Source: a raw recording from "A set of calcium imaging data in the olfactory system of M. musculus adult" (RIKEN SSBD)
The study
Two-photon GCaMP imaging in living mice of sensory neurons, their axon terminals in bulb glomeruli, and mitral/tufted cells. It compares activity under different nasal airflows and during odors at several dilutions.

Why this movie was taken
It is one trial of a series pairing valeraldehyde or benzaldehyde with periodic or continuous airflow. Here the labels imply valeraldehyde 1:100 with continuous airflow instead of sniff pulses; the odor itself may be pulsed. The signal is thought to come from mitral/tufted cell dendrites in glomeruli (inferred); GCaMP variant not recorded. Both panels show the same 509 x 24 µm strip, 0.66 µm per displayed pixel (enlarged 3x). Top: gray fluorescence, fixed contrast, lightly smoothed. Bottom: dF/F against the 47-52 s mean, 4 µm blur: black no change, red +30%, yellow +80%, white +150% or more, blue -25%, cyan -50%. 207 frames, 0.106 s apart, each the mean of 3 scans, cover 47.0-68.8 s of a 76 s recording. Stimulus times are not recorded; onset near 54 s is inferred from other trials in the series. No motion or bleaching correction; detector offset not subtracted.

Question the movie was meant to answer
Does fluorescence change around the presumed odor time under continuous airflow, and if so where along the strip, when, in which direction and for how long?

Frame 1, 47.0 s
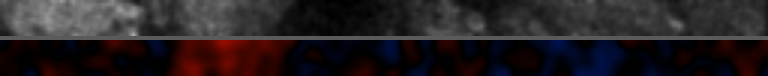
The strip probably crosses several glomeruli of the olfactory bulb, where sensory axons expressing the same odorant receptor converge on the apical dendrites of mitral and tufted cells. Glutamate from those axons depolarizes the dendrites and calcium enters, so GCaMP brightens; external tufted cells amplify the input and spread it through the tuft, while periglomerular and short-axon cells restrain it. Sniffing normally delivers odor in pulses, and airflow alone can drive some sensory neurons mechanically. Continuous airflow removes the pulses of air, though the odor itself may still be pulsed, so the trial asks what valeraldehyde evokes in each glomerulus without rhythmic airflow.

Before the presumed odor, the glomeruli are not uniformly quiet. One domain about 80 µm wide, glomerulus-sized, already sits roughly 10% above its own 47-52 s mean (up to 15% in its centre), while its brighter neighbour and the dimmer neuropil beyond the dark gap stay near baseline, with weak, patchy deviations that are probably mostly noise. Calcium is raised across almost the whole domain and stops near its borders, which suggests dendrites of one glomerulus active together rather than tissue movement. Spontaneous tufted-cell bursting or airflow-driven input could explain it; one frame cannot separate them. Resting brightness mixes indicator expression with calcium, so the brightest domain need not be the most active.

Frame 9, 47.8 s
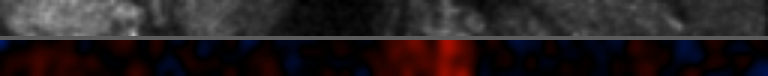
Calcium activity has passed from one glomerulus-sized domain to another, so the earlier elevation was a brief transient rather than a sustained state. The first domain loses most of its signal within about 0.1 s, dips about 5% below its mean by 47.3 s, then drifts back near baseline. That dip probably means its 47-52 s mean includes other bursts, not that its cells were inhibited.

From about 47.5 s, neuropil beyond the dark gap brightens over roughly 0.3 s. The rise covers about 60-70 µm at roughly 10% and is strongest, at 15-20%, in a narrow band about 12 µm wide, also visible in raw fluorescence, perhaps a thick dendrite or a cluster of tuft branches. The bright neighbouring glomerulus and the far neuropil barely change.

Glomeruli firing at different moments argue against a movement or brightness change shared by the strip. Local bursting, probably of external tufted cells coupled within each tuft, fits well; irregular receptor-neuron input remains possible. Both events precede the presumed odor.

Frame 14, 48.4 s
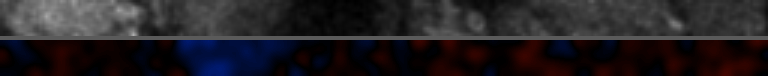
The second glomerular burst ends and leaves no sustained calcium elevation. Neuropil beyond the dark gap loses most of its rise within about 0.1 s. Only the narrow, probably dendritic band stays up slightly longer, and it too reaches baseline by 48.1 s. That decline is fast for many GCaMP variants, as was the first domain's, but both rises are only a few times the frame-to-frame noise, so their decay times are uncertain. Tissue landmarks hold still laterally, which leaves local activity as the better reading.

The first active domain, beside the brightest glomerulus, now falls about 5% below its mean (10% in places) across almost its full width, after a weaker dip at 48.0 s. The brightest glomerulus stays near baseline, so this is not a strip-wide dimming. Probably its tufts are between bursts, at a floor below a mean raised by activity; periglomerular inhibition could contribute, but this signal cannot show it.

Far neuropil shows weak, shifting rises from 48.2 s, too close to the noise to call a third burst. All this still precedes the presumed odor.

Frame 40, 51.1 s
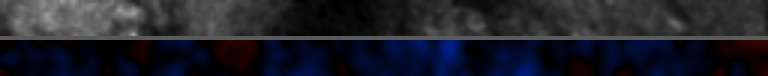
The two domains that fluctuated earlier keep going up and down without building a sustained response, still before the presumed odor. The domain beside the brightest glomerulus recovers from its dip by 48.8 s, rises about 5-10% on average at 49.6-49.9 s (up to 15% in places), then falls 5-8% below its mean by 50.3-50.7 s. The neuropil beyond the dark gap rises about 5% at 50.0-50.1 s, slips at 50.4-50.5 s, rises weakly again at 50.7 s and drops by 51.1 s, to about 9% below its mean along the narrow band.

The two domains follow their own time courses, neither together nor in opposition, so activity in one does not visibly suppress the other. Independent, weak bursting in separate tufts fits best, probably in external tufted cells; irregular receptor input could do the same. A ring-like profile next to the band is probably a juxtaglomerular cell body with GCaMP excluded from its nucleus. Its sharpness varies from frame to frame without following the first domain, which gives no support to a focal shift as the cause. The brightest glomerulus varies least.

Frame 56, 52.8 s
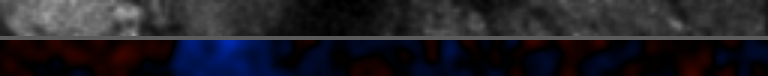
The glomerular domain beside the brightest glomerulus goes through another brief rise and then a deeper trough, still before the presumed odor. Its signal climbs from near baseline at 51.1 s to roughly 10% at 51.7-51.8 s, reaching 20% in its centre, stays partly raised at 52.0 s, drops below its mean by 52.3 s, and averages about -8% across nearly its full width at 52.8 s, with -14% in places. Far neuropil rises more weakly at 51.7 s and fades by 52.3 s, while neuropil around the narrow band does not join in.

The trough stops sharply at the brightest glomerulus, which is slightly up. That fits tufts of one glomerulus falling quiet together after a burst; inhibition by periglomerular cells is only a guess. The ring-like cell body is crisp at 52.0 s, when the domain is high, and softer at 52.5 s, when it is low, the reverse of some earlier moments, so its sharpness does not track the domain's signal. Tissue movement therefore has little support.

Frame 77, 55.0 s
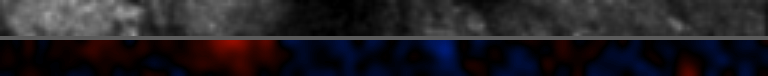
No clear odor response has emerged by 55.0 s, about a second past the presumed onset; the glomeruli are still fluctuating locally, as before. The domain beside the brightest glomerulus reaches baseline at 53.1 s, sinks about 7% below its mean at 53.4-53.5 s, then bursts at 53.7-53.9 s, averaging 10-12% and more in its centre. It is back at baseline by 54.0 s. At 54.9-55.0 s it rises again, by about 5% on average and 15% in its centre. This could be the start of a valeraldehyde response carried by receptor-axon input, but it is smaller than the burst a second earlier, so spontaneous tuft activity explains it equally well. Whether it persists should help separate the two.

Neuropil around the narrow band dips at 54.0 s, rises to about 10% along the band at 54.3 s, and is low again at 55.0 s, too brief for a sustained response. Far neuropil rises weakly at 53.1-54.1 s and fades by 54.3 s, so that rise had no lasting follow-up. The brightest glomerulus barely changes; either valeraldehyde has not driven it or the odor has not yet arrived.

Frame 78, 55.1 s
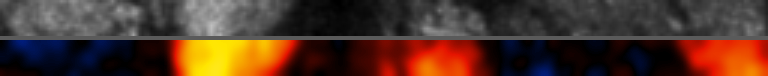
Three separate glomerular domains switch on almost together, the first clear sign of a valeraldehyde response. Within one 0.1 s step, the domain beside the brightest glomerulus jumps from roughly 5% to 60-75% above baseline across nearly its full width. The neuropil around the narrow band goes from slightly below baseline to about 30%, and up to 50% in places, and the far end of the strip reaches about 40%. All three also brighten in raw fluorescence.

Such simultaneity suggests shared input, probably odor-activated receptor axons releasing glutamate onto mitral and tufted dendrites, with external tufted cells spreading it through each tuft. An abrupt airflow change could also do this. The intervening neuropil stays near baseline and the brightest glomerulus dips only about 4%, so movement or a strip-wide brightness change is unlikely; receptor selectivity fits better. That dip might be lateral inhibition, but it is close to noise.

The step dwarfs every earlier fluctuation, so the small rise just before it was probably ongoing local activity, not the response starting.

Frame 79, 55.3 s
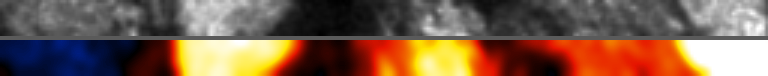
The response strengthens in all three active domains and recruits a fourth. The far end climbs most, from about 40% to at least 150% above baseline, overtaking the domain beside the resting-brightest glomerulus (now roughly 105-140%); the neuropil around the narrow band reaches about 80-100% in its core. Probably these glomeruli are still receiving receptor-axon glutamate, with dendritic calcium building as tufts depolarize, though indicator kinetics also shape the climb.

The neuropil between the band and the far end, flat at 55.1 s, now rises 30-45% over about 80 µm and brightens in raw fluorescence too. It could be a more weakly driven glomerulus crossing threshold later, or could gain some out-of-focus light from the far end; its fairly even rise favours its own activity.

The resting-brightest glomerulus deepens its dip to about 8% below its mean across most of its width, several times its pre-odor noise, so the dip now looks real. Lateral inhibition through short-axon and periglomerular cells would fit, but so would a drop in its own receptor drive or a pause in ongoing activity.

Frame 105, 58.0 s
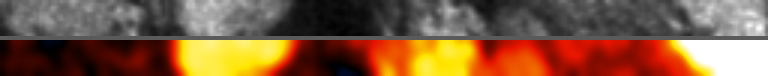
Odor drive reaches the tufts as a regular train of pulses rather than one steady push. After the onset surge, the strong domains rise and fall together about every 0.6 s, peaking near 55.5, 56.0, 56.6, 57.3 and 57.8 s, a rhythm absent before the odor. Calcium does not empty between pulses. The domain beside the resting-brightest glomerulus swings between 120-135% and 85-115%, and the band's core between 120-140% and 70-85%; the far end stays saturated, but its raw fluorescence pulses too. The odor itself is probably pulsed, since this series' artificial sniffs also come every 0.6 s, and in other recordings mitral and tufted cells follow 2 Hz odor pulses (PMC9145232). Slightly shrinking peaks could reflect receptor adaptation or presynaptic inhibition.

Weaker domains follow later and adapt differently. The fourth surges to about 90% at 55.5 s, then reaches only 20-40% per pulse, lagging the band by about 0.15 s. The fifth, about 40 µm wide beside the band with a dome-shaped border, swings between 60% and 20-30%, lagging by about 0.08 s.

The resting-brightest glomerulus recovers from its dip by 55.7 s and then pulses in near-antiphase, from about -4% to +14%. Phasic inhibition or phasic loss of drive would fit; sustained inhibition would not.

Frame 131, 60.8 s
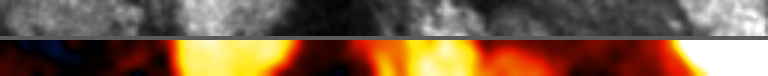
Valeraldehyde keeps arriving in pulses, and the responding glomeruli rise and fall with each one. Five more cycles follow at about 0.6 s, with peaks near 58.3-58.4, 59.0, 59.6, 60.2 and 60.8 s. The domain beside the resting-brightest glomerulus swings between about 105-117% and 58-72%, the band's core between 110-120% and 50-60%, and the far end drops out of saturation only at the troughs. The fifth domain falls to 10-17% each time and refills to about 45%, still slightly after the band. These troughs are therefore gaps between pulses, with calcium clearing from the dendrites, not adaptation or odor offset.

Peaks and troughs both sink slowly, by roughly 10-20% over this stretch, as receptor adaptation or gradual presynaptic inhibition would allow.

The resting-brightest glomerulus does the opposite, about 8-11% up at each trough and at or just below its mean at each peak. Landmarks stay in place to within a few tenths of a micrometre. In another trial of this series, with plain-air sniffs before odor, this glomerulus rises in step with its neighbours, so its antiphase here is probably an odor effect: lateral inhibition, or receptor input weakened by each pulse.

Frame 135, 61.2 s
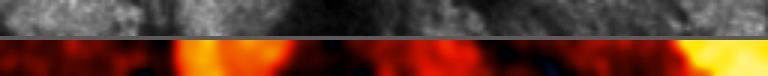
The odor pulses appear to stop: the glomeruli pass their usual trough and keep losing calcium. The tenth pulse peaks at 60.8-60.9 s, and at 61.1 s the domains are at ordinary trough levels. By 61.2 s they lie below every earlier trough, with the domain beside the resting-brightest glomerulus at about 50%, the band neuropil at 20-30%, the far end out of saturation near 100%, and the fifth domain close to baseline.

This points to weakened receptor-axon drive: either valeraldehyde ending about 6 s after the response began, or a missed pulse. Whether calcium recovers should separate them. The band and the weakest tufts empty first; the domain beside the resting-brightest glomerulus and the far end clear more slowly.

The resting-brightest glomerulus again moves oppositely, about 4% below its mean at 60.9 s and about 10% above it by 61.2 s, as it did at each earlier trough. Release from pulsed inhibition, or return of its own drive, would fit; tissue landmarks stay in place laterally.

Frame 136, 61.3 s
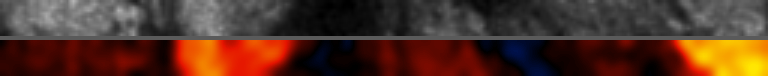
The odor-driven glomeruli keep losing calcium with no sign of recovery, as expected if receptor-axon glutamate release has dropped and the tufts are clearing what entered. In 0.1 s, the domain beside the resting-brightest glomerulus falls from about 50% to 35-40%, and the far end from about 100% to 70%. The band neuropil drops from 20-30% to about 12%, losing its stronger core.

The band halves in one step, fast for GCaMP but not far from the losses of about a third per step it showed between pulses. It also clears faster than the two strong domains, so its dendrites may extrude calcium more quickly, or lose their drive more completely; a single decay rate does not fit all domains.

Neuropil between the band and the fourth domain, probably including the fifth, now sinks about 5% below its mean in places. That could reflect inhibition or lost spontaneous activity. The resting-brightest glomerulus stays about 10% raised, arguing against uniform dimming. The next pulse, if any, would be due about now, so odor offset and a single missed pulse are not yet separable.

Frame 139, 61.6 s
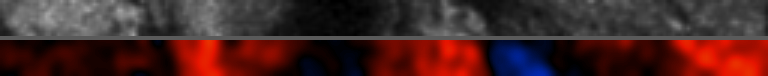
The two most strongly driven glomeruli keep clearing calcium and the pulse due near 61.4 s does not come, so valeraldehyde's drive has probably ended. The far end loses more than half over 0.3 s, from about 70% to 25-30%, and the domain beside the resting-brightest glomerulus falls to about 30% in its brightest strip but 10-18% toward the dark gap.

The band neuropil breaks that pattern. It bottoms out near 8% at 61.4 s, then climbs to about 20%, and to 25-30% along its core, also brightening in raw fluorescence. Since the strong glomeruli do not recover with it, this looks like renewed local tuft activity after the response rather than renewed odor input. Next to it, the fifth domain sinks to about 9% below its mean across most of its width, which lateral inhibition or a pause in ongoing activity could explain. A repeat valeraldehyde trial shows the same two opposite changes after its response, which makes an accidental focal shift at their shared border an unlikely cause.

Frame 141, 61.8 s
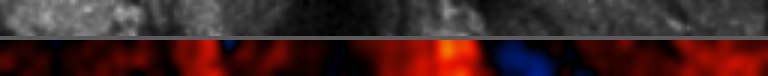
The glomeruli around the dark gap are now clearly on separate courses: the two most strongly driven continue to empty of calcium while the band neuropil builds up. The far end slides from about 27% to 18%, and the domain beside the resting-brightest glomerulus eases to roughly 20-25% in its brightest strip and lower toward the gap. Both are approaching baseline without a rebound, as expected once valeraldehyde's drive has fallen.

The band neuropil climbs mostly by 61.7 s and then levels off, averaging about 40% along the narrow, probably dendritic band, with spots near 50%, and 20-30% around it. With no matching rise in the strong glomeruli, renewed local firing, probably of external tufted cells, remains the best reading; rebound after odor-evoked inhibition is a guess.

The fifth domain stays about 7% below its mean, neither deepening nor clearly recovering as the band rises. This weakens growing lateral inhibition from the band as the link between them.

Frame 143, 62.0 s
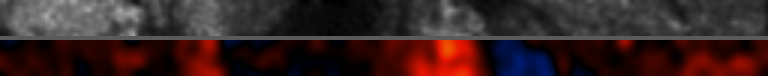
Valeraldehyde's response has nearly drained from the two most strongly driven glomeruli, while the neuropil around the narrow band stays active. The far end slips from roughly 18% to about 10%. The domain beside the resting-brightest glomerulus keeps 15-20% only in a strip about 15-30 µm wide, its side toward the dark gap now near baseline. Its tufts are not emptying evenly; the remaining patch may hold the most strongly driven or still-firing branches.

The band's core holds about 33-37%, slightly below its 61.8 s level, and its weak flank toward the gap fades. Calcium here fell by about half in one step at 61.3 s, so a plateau of about 0.3 s suggests continued entry, probably from ongoing tufted-cell firing, rather than slow indicator decay.

The fifth domain stays about 6% below its mean across roughly 40 µm. Sustained inhibition or lost spontaneous activity would fit. The same pairing of a raised band and a low fifth domain follows the response in a repeat valeraldehyde trial, so a chance focal shift is unlikely.

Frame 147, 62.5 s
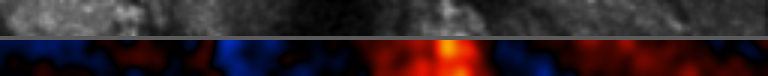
The two most strongly driven glomeruli finish emptying, while the band neuropil strengthens again. The last patch beside the resting-brightest glomerulus eases from about 15-20% to 5% or less by 62.5 s, so it was probably residual calcium rather than still-firing branches. The same domain's gap-facing side sinks to about 5-10% below its mean, much like its pre-odor troughs, which fits tufts falling quiet between bursts; inhibition remains possible. The far end is back around baseline.

The band's core climbs from about 33% to 45%, with spots near 60%, mostly after 62.2 s, and its flank toward the gap regains 10-20%. The slight decline at 62.0 s was therefore only a pause, and continued calcium entry, probably from tufted-cell firing, looks more likely. The fifth domain's deficit shrinks slightly as the band rises, which argues against inhibition scaling with the band's activity as their link.

The resting-brightest glomerulus slips about 3-5% below its mean without strong odor-driven neighbours, so lateral inhibition from them cannot explain every small dip.

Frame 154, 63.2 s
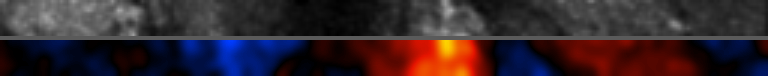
The domain beside the resting-brightest glomerulus now falls quiet across nearly its whole width, while the band neuropil stays active. The strip that kept calcium longest is slightly below its mean by 62.9 s. By 63.2 s the trough spans about 80 µm, averaging 10-13% below the mean and locally 20%. This is deeper than any pre-odor trough, which averaged at most about 8%, so its tufts have probably stopped both odor-driven and spontaneous firing; post-odor inhibition is possible.

The band's core dips from about 45% to 37% at 62.9-63.0 s, then recovers to about 53%, with spots near 70%. Lasting nearly 2 s, this activity is more than a brief burst: repeated tufted-cell firing or an odor-offset response fits better. It also lacks the 0.6 s rhythm of the odor response, so it is not driven by further pulses. The quiet domain keeps sinking through that dip, arguing against tight reciprocal inhibition.

Neuropil between the fifth domain and the far end regains about 10%, probably ongoing activity. The resting-brightest glomerulus stays within a few percent of baseline, so the trough is local.

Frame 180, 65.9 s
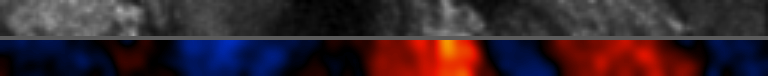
The glomeruli settle into a lasting post-odor pattern rather than returning to their earlier fluctuations. The domain beside the resting-brightest glomerulus stays about 14-17% below its mean from 63.8 to 65.3 s, lowest near 64.7 s, and has eased to about -10% by 65.9 s. Its pre-odor troughs were shallower and lasted under a second. Prolonged inhibition by periglomerular or short-axon cells, reduced receptor-axon release, or intrinsic tuft silence after strong firing could all hold calcium low.

The band's core eases from about 53% to 36-38% by 64.1 s, then fluctuates around 37-50%, with 12-30% around it. More than 4 s of elevation is too long for residual odor calcium and favours persistent tufted-cell firing. The fourth domain fluctuates at 8-18%.

The fifth domain reaches baseline at 63.6 s, then dips again. A stable mosaic of gains and losses could come from slow focal drift, but a repeat valeraldehyde trial reproduces it almost exactly, whereas benzaldehyde trials leave the quiet domain raised and the band at baseline. An odor-specific after-effect therefore fits better than drift.

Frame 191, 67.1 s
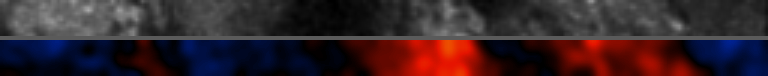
The post-odor pattern persists and loosens slightly, with no new odor-like response. The band neuropil remains active, its core mostly at 40-48%, with a low frame of about 35% at 67.1 s that is within its usual frame-to-frame scatter. Persistent tufted-cell firing would fit. The fourth domain stays at about 8-18% without a trend.

The domain beside the resting-brightest glomerulus recovers from about 10% below its mean to about -4% at 66.6 s, nearly touches baseline at 66.7 s, drops back to -9% at 66.9 s, then eases to roughly -4%. Its suppression is therefore wearing off unevenly, although that lift is too small to call a burst. The fifth domain wavers between about -7% and baseline, close to noise.

The far end, once the strongest responder, now sits about 5-7% low. Post-response quiet in both strong glomeruli is plausible, but the resting-brightest glomerulus is also about 4% low, so uncorrected bleaching may contribute.

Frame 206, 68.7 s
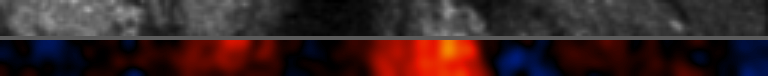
The glomerulus beside the resting-brightest one breaks its post-odor quiet and resumes brief, pre-odor-like fluctuations. Its calcium climbs from about -4% to about 13% (near 20% in its centre) at 67.6-67.7 s, falls to about -5% by 68.2 s, then returns to about 11% by 68.7 s. Suppression lasting roughly 4.5 s after valeraldehyde was therefore reversible, and bleaching cannot explain it. A repeat trial shows a similar trough and recovery. Probably its tufts are bursting again as inhibition or reduced receptor-axon release wears off. The roughly 1.1 s spacing matches no odor pulse rhythm, and two peaks cannot establish one of their own.

The band neuropil does not share these swings. Its core fluctuates around 35-50% and ends near 42%. Activity persisting more than 7 s after the odor response collapsed favours continued tufted-cell firing. The fourth domain weakens from about 15% to 5%, and the far end stays slightly low.

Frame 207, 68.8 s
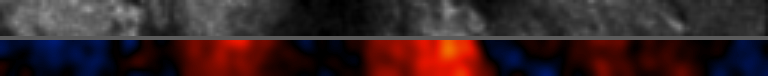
The glomeruli keep the activity they had 0.1 s earlier, with no new event before the movie ends. The domain beside the resting-brightest glomerulus holds its second rise at about 12-17%, consistent with renewed spontaneous tuft bursting. The band's core stays near 40%, so its raised state outlasts the movie. The resting-brightest glomerulus sits about 4% below its mean as its neighbour stays up, a difference no larger than its usual post-odor flicker.

Over the whole movie, three domains rose together at 55.1 s, weaker neighbours joined within about 0.3 s, and all pulsed about every 0.6 s through ten peaks before calcium cleared from 61.1 s. Valeraldehyde therefore probably drove selected glomeruli for about 6 s in pulses of its own, despite continuous airflow, although stimulus times are unrecorded and an airflow change could contribute. The resting-brightest glomerulus pulsed in antiphase, so the same odor pulse excited some tufts while weakening activity in another. Afterwards, one strong responder stayed quiet for roughly 4.5 s and the band stayed active, a difference that repeats in a second valeraldehyde trial and so probably belongs to the glomeruli and the odor rather than to drift.

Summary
Olfactory receptor axons release glutamate onto mitral and tufted dendrites in glomeruli. Calcium then enters the dendrites and brightens GCaMP, while local interneurons restrain the input. Before the presumed odor (47.0-55.0 s), individual domains rose and fell by roughly 5-20%, independently of each other, probably from spontaneous tuft bursting.

At 55.1 s three separated domains switched on within one 0.1 s step: the glomerulus beside the resting-brightest one, neuropil around a narrow, probably dendritic band, and the far end. Weaker neighbours joined within about 0.3 s. For about 6 s all of them pulsed every 0.6 s, through ten peaks, on top of raised calcium. The odor was therefore probably delivered in pulses. Weaker domains lagged the band by 0.08-0.15 s, and the resting-brightest glomerulus pulsed in near-antiphase. Peaks shrank slowly, then calcium collapsed from 61.1 s.

Recovery differed. The two strongest domains drained by about 62.5 s, and the one beside the resting-brightest glomerulus stayed below its mean for roughly 4.5 s before fluctuating again from 67.4 s. The band re-brightened from 61.5 s and its core was still at about 40% at 68.8 s.

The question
Yes: fluorescence changes near the presumed odor time, in selected places. Three domains increase together at 55.1 s, about 1 s after the inferred onset; 55.0 s against 55.1-55.3 s shows the switch. They stay raised, pulsing, to about 61.0 s, and 61.2 s shows the fall below every earlier trough. The resting-brightest glomerulus dips about 9% at onset, then swings between about -4% and +14% against the others. Decreases and the band's renewed rise follow (61.5-68.8 s).

The movie answers where, when, direction and duration clearly, but attribution to valeraldehyde only partly. Stimulus times are unrecorded. Benzaldehyde trials with continuous airflow excite much the same domains with the same 0.6 s pulsing, so the map alone does not identify the odor; the after-effects differ. In a periodic-airflow trial, plain-air sniffs alone move these domains by only about 5-15%, so mechanical input is unlikely to explain the large response. One trial of each kind cannot fix what continuous airflow changes.

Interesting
1. Calcium pulses every 0.6 s under continuous airflow, with domain-specific lags. Pulsed odor delivery is the simplest cause, and mitral and tufted cells are known to follow 2 Hz odor pulses (PMC9145232). Lags could come from receptor input or local circuits. Confidence: high for the rhythm and lags, moderate for the cause. Test: record odor concentration at the nose and image receptor axons with dendrites.

2. After the odor, the band stays raised for more than 7 s while the domain beside the resting-brightest glomerulus goes quiet for about 4.5 s. A repeat valeraldehyde trial shows the same pattern and benzaldehyde trials do not, which argues against focal drift. Persistent tufted-cell firing and prolonged inhibition or reduced receptor release could explain it. Confidence: high that it is real, low on mechanism. Test: image axon terminals and dendrites together, then block GABA-B or GABA-A receptors locally.

3. The resting-brightest glomerulus pulses in antiphase during odor, yet rises in step with the others during plain-air sniffs of another trial. Lateral inhibition or odor-suppressed receptor input could cause this; elsewhere, suppressed mitral/tufted calcium usually came with suppressed glutamate input (PMC8059884). Confidence: moderate. Test: image glutamate and calcium together in this glomerulus.

